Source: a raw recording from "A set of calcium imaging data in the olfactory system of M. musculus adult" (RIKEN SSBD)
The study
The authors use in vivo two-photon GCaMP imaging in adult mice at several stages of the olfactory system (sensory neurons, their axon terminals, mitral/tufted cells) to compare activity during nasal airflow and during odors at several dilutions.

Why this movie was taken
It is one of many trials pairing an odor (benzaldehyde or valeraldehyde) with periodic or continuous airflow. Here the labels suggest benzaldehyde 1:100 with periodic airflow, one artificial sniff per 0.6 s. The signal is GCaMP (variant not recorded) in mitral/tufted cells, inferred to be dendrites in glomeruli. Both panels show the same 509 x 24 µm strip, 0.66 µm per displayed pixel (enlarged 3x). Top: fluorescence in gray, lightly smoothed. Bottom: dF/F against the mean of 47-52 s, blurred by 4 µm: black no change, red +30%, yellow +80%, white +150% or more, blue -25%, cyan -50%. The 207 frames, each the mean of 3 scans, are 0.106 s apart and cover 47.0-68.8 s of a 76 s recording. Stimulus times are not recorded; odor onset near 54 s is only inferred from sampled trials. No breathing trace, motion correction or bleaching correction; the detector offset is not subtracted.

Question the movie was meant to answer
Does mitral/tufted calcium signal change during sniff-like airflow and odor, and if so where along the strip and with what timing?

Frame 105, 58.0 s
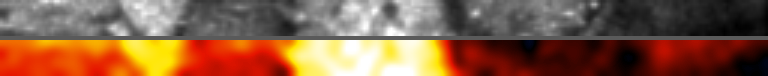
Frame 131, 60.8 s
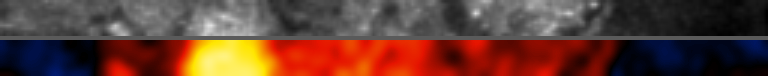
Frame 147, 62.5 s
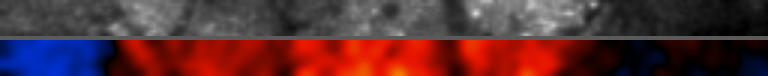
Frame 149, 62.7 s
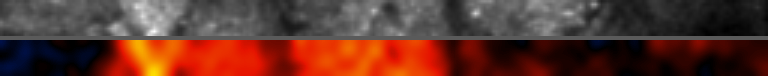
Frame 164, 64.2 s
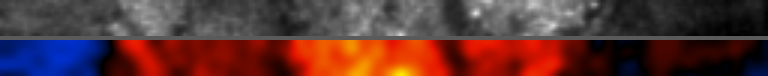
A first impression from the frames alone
Early-phase tufts skip one whole sniff when the strong odor response ends, while the late-phase glomerulus peaks highest. Seen: after the tenth strong burst (about 60.3 s) the early-phase tufts fall through 60.8 s. The inner end goes below its mean by 61.3 s, with no burst near 60.9 s. The former gap reaches its largest peak (about 96%) at 60.8 s and stays up past 61.0 s. The airflow-responsive patch still pulses on time, so airflow probably did not pause. Before odor the end tufts fired on every sniff, so simple loss of odor should return them to the small airflow beat, not to silence. Inference: inhibition built up during odor outlasts the drive by one sniff and spares or releases the late group. Alternatives are a short receptor refractory state or a valve-switching artifact in the flow that reaches only some receptors. A repeat trial is reported to lose the same sniff.

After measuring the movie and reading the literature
First sniff after odor nearly skipped in places
In both benzaldehyde trials with artificial sniffs, the two end regions of the strip almost miss the first sniff after the odor ends and resume one sniff later on the old clock; no blank, airflow or odor trace exists, so a valve effect and several biological causes all remain possible.

The cause is untested here: there is no blank-valve trial, flow trace, odor trace, sensory-terminal recording or inhibition block. What follows is a timing result from two trials of one strip.

Air is drawn through the nose once every 0.6 s, and mitral/tufted tufts in several glomeruli brighten with each artificial sniff even without odor. Benzaldehyde turns these beats into ten strong bursts. At offset the two end regions nearly miss the next sniff, then resume one cycle later on the original clock. In 2 of 2 trials this cycle is weaker than each of 30 other usable cycles, at every decay constant tried, and it holds in all 34 and all 16 columns of the two regions. The inner end gives 4 and -2 units where its pre-odor beat was 40 and 44, then 89 and 90. A normal beat added at that moment is recovered, so decay does not hide one; a residual of up to 42% may remain in the outer end. The dip below the mean is mostly an ordinary trough.

The selective pattern is less clear than first reported. The airflow patch keeps time in both trials. The middle glomerulus skips in only one. The late glomerulus has a wider last burst in both, but a higher one than its ramp predicts only in the second. It fires late only during odor and returns to early phase straight afterwards, so the wide burst may be two bursts merged, not a release from inhibition.

With valeraldehyde the first post-odor beat falls in all six regions, including the airflow patch and the late glomerulus, with gradual recovery in the early regions. That speaks against phase-selective sparing and for either broad suppression or a common disturbance. Under continuous airflow the inner end sinks after offset in 3 of 3 trials, the outer end in 0 of 3.

A biological after-effect, peripheral or in the bulb, is somewhat more likely (60%) than a switching effect (33%). A full airflow pause is unlikely in benzaldehyde because the patch misses no pulse.

Could the processing have made this? Each frame averages three scans, giving 5.7 samples per sniff; this cannot delete one cycle among 31, and dropped frames would have shifted the clock. It can merge neighbouring bursts, as in the late glomerulus. The strip is 24 µm tall, with no offset subtraction, so percentages are not absolute. The excerpt ends at 68.8 s, before full recovery.

Post-odor suppression of responding glomeruli is known (PMC13066794). What remains new is the one-sniff timing in two trials, and the probable source paper, which could not be read, may already show it.

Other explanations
1. Valve or stimulus-switching effect (about 33%). For: the loss comes directly after offset; in valeraldehyde all six regions lose the first beat, as a common disturbance would cause; B then beats at twice its pre-odor size, suggesting residual odor, so one purged sniff followed by contaminated sniffs is possible. Against: E keeps full pulses in both benzaldehyde trials; valeraldehyde recovery is graded. Untested: no blank, flow or odor trace.
2. Complete pause of airflow (under 5% in benzaldehyde). E does not miss a pulse; when airflow apparently stops in trial 31 (about 73 s; inferred, one event) all six regions lose pulses. A partial change in flow is not excluded.
3. Indicator decay hiding a normal beat (under 3%). An added normal beat is recovered. Decay does exaggerate the silence: up to 42% of A's beat may remain.
4. Phase shift rather than loss. Good evidence in C. In A and B the deconvolved trace shows no displaced burst of normal size in that cycle, but a small shifted one is possible at 0.106 s sampling.
5. Movement, splicing or averaging (under 2%). See full report.

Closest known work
Nearest: PMC13066794 (opened, passages read). Same: mouse mitral/tufted glomeruli active during odor are suppressed after it, others become active; release of odor-evoked inhibition suggested. Differs: awake mice, passive odor presentation, no artificial sniff clock and no single lost airflow beat in the passages read. Left as new: only the one-sniff timing, in two trials.
PMC6397952 (opened, passages read): mitral/tufted spikes depend on concentration change between sniffs, mostly firing less for a decrease. Same: sniff-scale history. Differs: concentration steps, no loss of an airflow beat in the passages read.
PMC8059884 (opened, passages read): suppressed mitral/tufted calcium nearly always matched by reduced glutamate input; bears on mechanism.
PMC7378796 (opened, passages read): sniff-locking and GCaMP6f kinetics; no offset skip in the passages read.
Patterson et al. 2013 (not opened): cited for odor information persisting after offset.
PMC3098702: not in the open collection.

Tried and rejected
Changed after the check: I had treated F as spared (wrong on its own grid), C's wider burst as a sign of release (its phase shift explains it at least as well), and continuous-airflow suppression as general (A 0 of 3). Rejected: 'silence'; B below its ordinary trough; D skipping in trial 27 (0 of 42 columns); repeatable extra height in C; a clock reset; image shift. In trial 26 F is already suppressed during odor, so its low value at offset is not a post-odor effect. Gray-panel percentages exceed the dF/F panel because the black level is unknown; used only within a region. Continuous-airflow regions in trials 26 and 30 were shifted by 5 bins by eye. Searches found no report of a single skipped sniff.

